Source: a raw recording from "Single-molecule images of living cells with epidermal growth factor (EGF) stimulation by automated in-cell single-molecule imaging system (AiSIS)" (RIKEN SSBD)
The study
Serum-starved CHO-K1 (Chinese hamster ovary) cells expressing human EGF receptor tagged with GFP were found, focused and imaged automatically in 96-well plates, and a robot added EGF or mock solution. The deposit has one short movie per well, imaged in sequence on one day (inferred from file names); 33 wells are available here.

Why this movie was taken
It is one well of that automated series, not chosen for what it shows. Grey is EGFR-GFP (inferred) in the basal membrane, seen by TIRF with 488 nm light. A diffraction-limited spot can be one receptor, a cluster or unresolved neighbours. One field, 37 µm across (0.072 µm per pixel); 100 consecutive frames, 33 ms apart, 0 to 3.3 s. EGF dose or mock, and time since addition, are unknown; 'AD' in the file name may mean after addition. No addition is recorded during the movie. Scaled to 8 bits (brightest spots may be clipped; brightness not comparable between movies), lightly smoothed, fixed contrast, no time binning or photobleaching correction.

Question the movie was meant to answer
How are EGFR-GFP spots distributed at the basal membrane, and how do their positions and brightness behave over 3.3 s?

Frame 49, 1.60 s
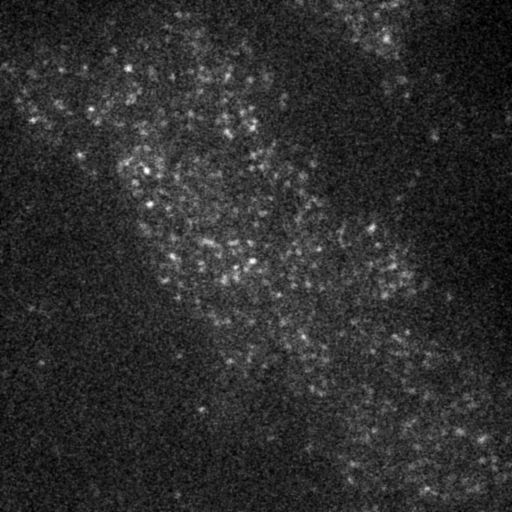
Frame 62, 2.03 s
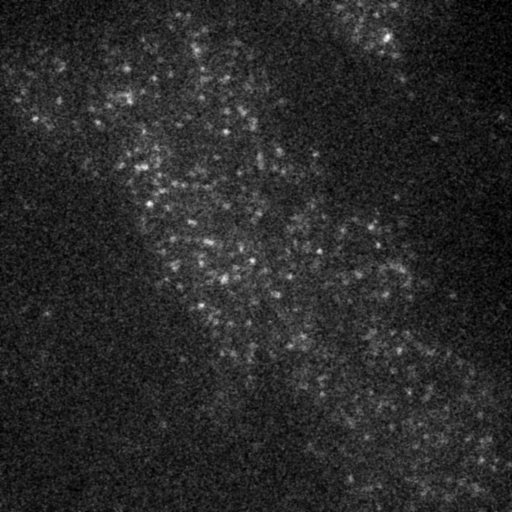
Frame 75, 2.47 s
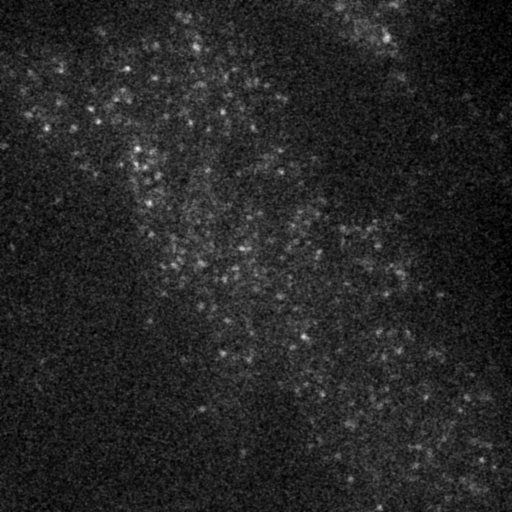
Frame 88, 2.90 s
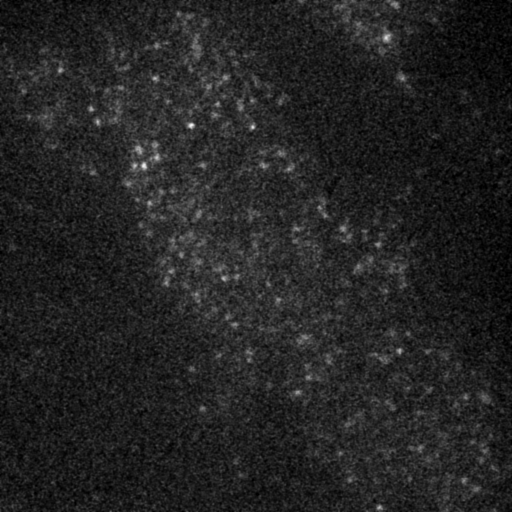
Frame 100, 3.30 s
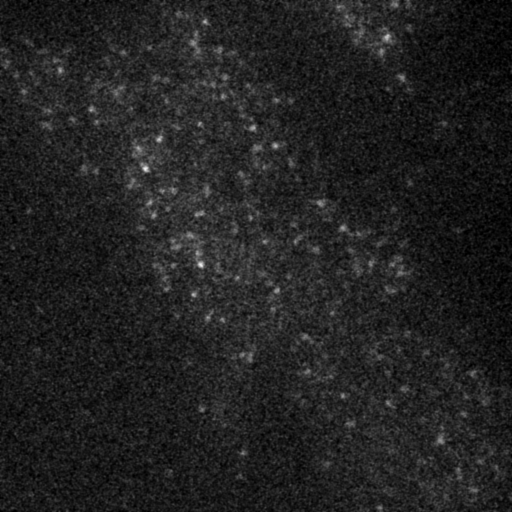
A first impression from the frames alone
A 2 to 3 µm receptor-rich patch outlasts the surrounding membrane and resolves into many close sites. Seen: this region is already crowded at 0.00 s, hazy around 1.5 to 1.6 s, and from about 2.47 to 2.90 s shows roughly eight to ten close spots while the membrane beside it is much darker. The notes called the haze transient, but the patch as a territory seems to last the whole movie, with only its internal spots changing. Known: EGFR is slowed in coated pits and in cytoskeletal or lipid compartments. Inference: several traps may sit together in one micron-scale platform (an endocytic hot spot, adhesion-linked zone or ruffle base), so the reused sites may belong to one structure. Closer or folded membrane, or brighter illumination there, would look similar.

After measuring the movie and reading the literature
A lasting receptor-rich patch near a cell's edge
In the one cell examined, one area about 2 µm wide near the edge carries roughly twice the EGF-receptor signal of its surroundings for all 3.3 seconds, but four other areas of the same cell also stay enriched, and nothing measured shows that receptors are trapped there.

What is missing comes first. The test that would settle this, a membrane dye in the same TIRF field, cannot be run; no other movie could be opened. Everything below concerns one patch in one cell of unknown treatment.

The cell carries a stationary EGFR-rich area near its upper left margin, 1.5-2.1 µm across. Its signal is 1.7 times its neighbours' at first and 2.0-2.6 times later, and it leads the cell relative to the median in 8 of 10 time blocks. Averaging did not create it: in 18 of 20 single frames no other disc equals it. Drift and clipping do not explain it, nor does the margin: excluding it leaves 1.67-2.59. Background subtraction does matter: the size of the ratio, and first place by ratio, shift with 20% more or less background. The deposited smoothing and 8-bit scaling blur crowded spots, so part of the haze may be unresolved spots.

It is not unique. Five of 61 separate discs stay enriched throughout, one of them at the opposite margin with almost the same contrast, and the whole density map is stable over the movie (correlation 0.73). A sixth bright area near (240,265) rises and falls. The patch does not fade unusually slowly (22nd percentile), and its rising ratio owes something to fast-dimming neighbours. I count five to seven spots per frame, not eight to ten, where detection is poor. Haze becoming spots is what bleaching of a crowded field would give.

Spots are only about 10% brighter late, so most of the excess is more receptors. Twofold brighter light should also bleach faster, which is not seen, though that control is weak. Track length and motion are ordinary, but with 18 tracks a twofold longer dwell would be missed about one time in three. Reuse of sites is high in raw terms (97th percentile) yet ordinary once density is allowed for (61st); pattern persistence is at the 83rd-90th percentile. Traps are therefore neither supported nor excluded.

The cause remains untested. More membrane in the TIRF layer is my preferred reading, at about 40%. Topography producing apparent clusters is published (PMC11217499), as are EGFR in coated pits (PMC4648588) and clathrin hot spots (PMC2731173); reported EGFR domains are much smaller. Passages read in the group's paper do not describe patches. Only this further example is new.

Technical note: noise in consecutive frames correlates 0.4-0.5, so frame-to-frame steps in this file are not independent.

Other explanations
1. Retention by several traps (coated-pit hot spot, plaque, adhesion): about 20%. For: 18 late tracks start there against 6.5 expected; that exceeds the 99th percentile (17), but other discs reach 26. Site reuse is 15/18 against 7.0 at random. Raw reuse fraction is at the 97th percentile of 101 discs, and static-pattern correlation at the 83rd-90th. The earliest pooled tracks (start in frames 1-25) have lower MSD5, 0.021 against 0.030. Against: reuse corrected for local density is ordinary (61st percentile; 50th with a longer gap); no longer dwell or slower motion per track. Not excluded, because power is low.

2. Chance or choice: the extreme of an uneven but stable density map: about 20%. For: 5 of 61 discs persist and the early-late map correlation is 0.73. Against: the patch leads the cell in nearly every single frame sampled.

3. Brighter illumination or closer membrane as the main cause: about 10%. Against: twofold excitation predicts about twofold spot brightness and bleaching; neither is seen. The bleaching control is weak (rho 0.20; non-monotonic by tercile 0.71, 0.88, 0.80). The neighbouring cell in dimmer light loses less (0.29).

4. Out-of-focus or internal pool: about 10%. For: slower loss. Against: lag-2 fluctuation per signal at the 55th-93rd percentile, so not a mostly static glow; moving endosomes are not excluded.

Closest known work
NEAREST: PMC11217499 (passages opened): folds, ruffles and collapsed filopodia make random membrane proteins look clustered at the basal face; a membrane dye separates this from true clustering. Differs: TfR and CD59, super-resolution. Left as new here: only one further example, EGFR-GFP in one CHO-K1 cell, at 2 µm over 3.3 s, with cause undetermined.

PMC4648588 (passages opened): immobile EGFR aggregates in coated pits; confined phosphorylated EGFR concentrates around immobile EGFR. Same receptor and TIRF tracking; has clathrin and activity markers, pit scale.

PMC2731173 (passages opened): reused clathrin hot spots (under 500 nm) and plaques, over minutes. Smaller, slower, clathrin label.

PMC8850434 (passages opened): EGF grows flat clathrin lattices holding EGFR and beta5-integrin; single lattices about 0.04 µm2, far below 2-3 µm2.

PMC3314600 (passages opened): ErbB1 domains about 60-250 nm. PMC11548882 (passages opened; related group): EGFR nanodomains tens of nm, aggregation radius about 0.2 µm.

PMC8907216, PMC10250379, PMC3046177: search hits only, not opened.

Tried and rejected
Withdrawn from my first version after checking: that the patch tops the cell in every block (it is 8 of 10), and that no margin disc matches it (one does for lasting contrast). Lag-1 covariance: rejected, because background noise in consecutive frames correlates 0.41-0.51 at lag 1 and is near 0 beyond; lag 2 used. Spot density as proof of many sites: rejected, detection is poor there. Site reuse as proof of traps: significant against a random null, ordinary against other discs once density is allowed for. Poisson P = 1.6e-4 for late starts: not used as proof, since tracks break and the patch was chosen as an extreme.

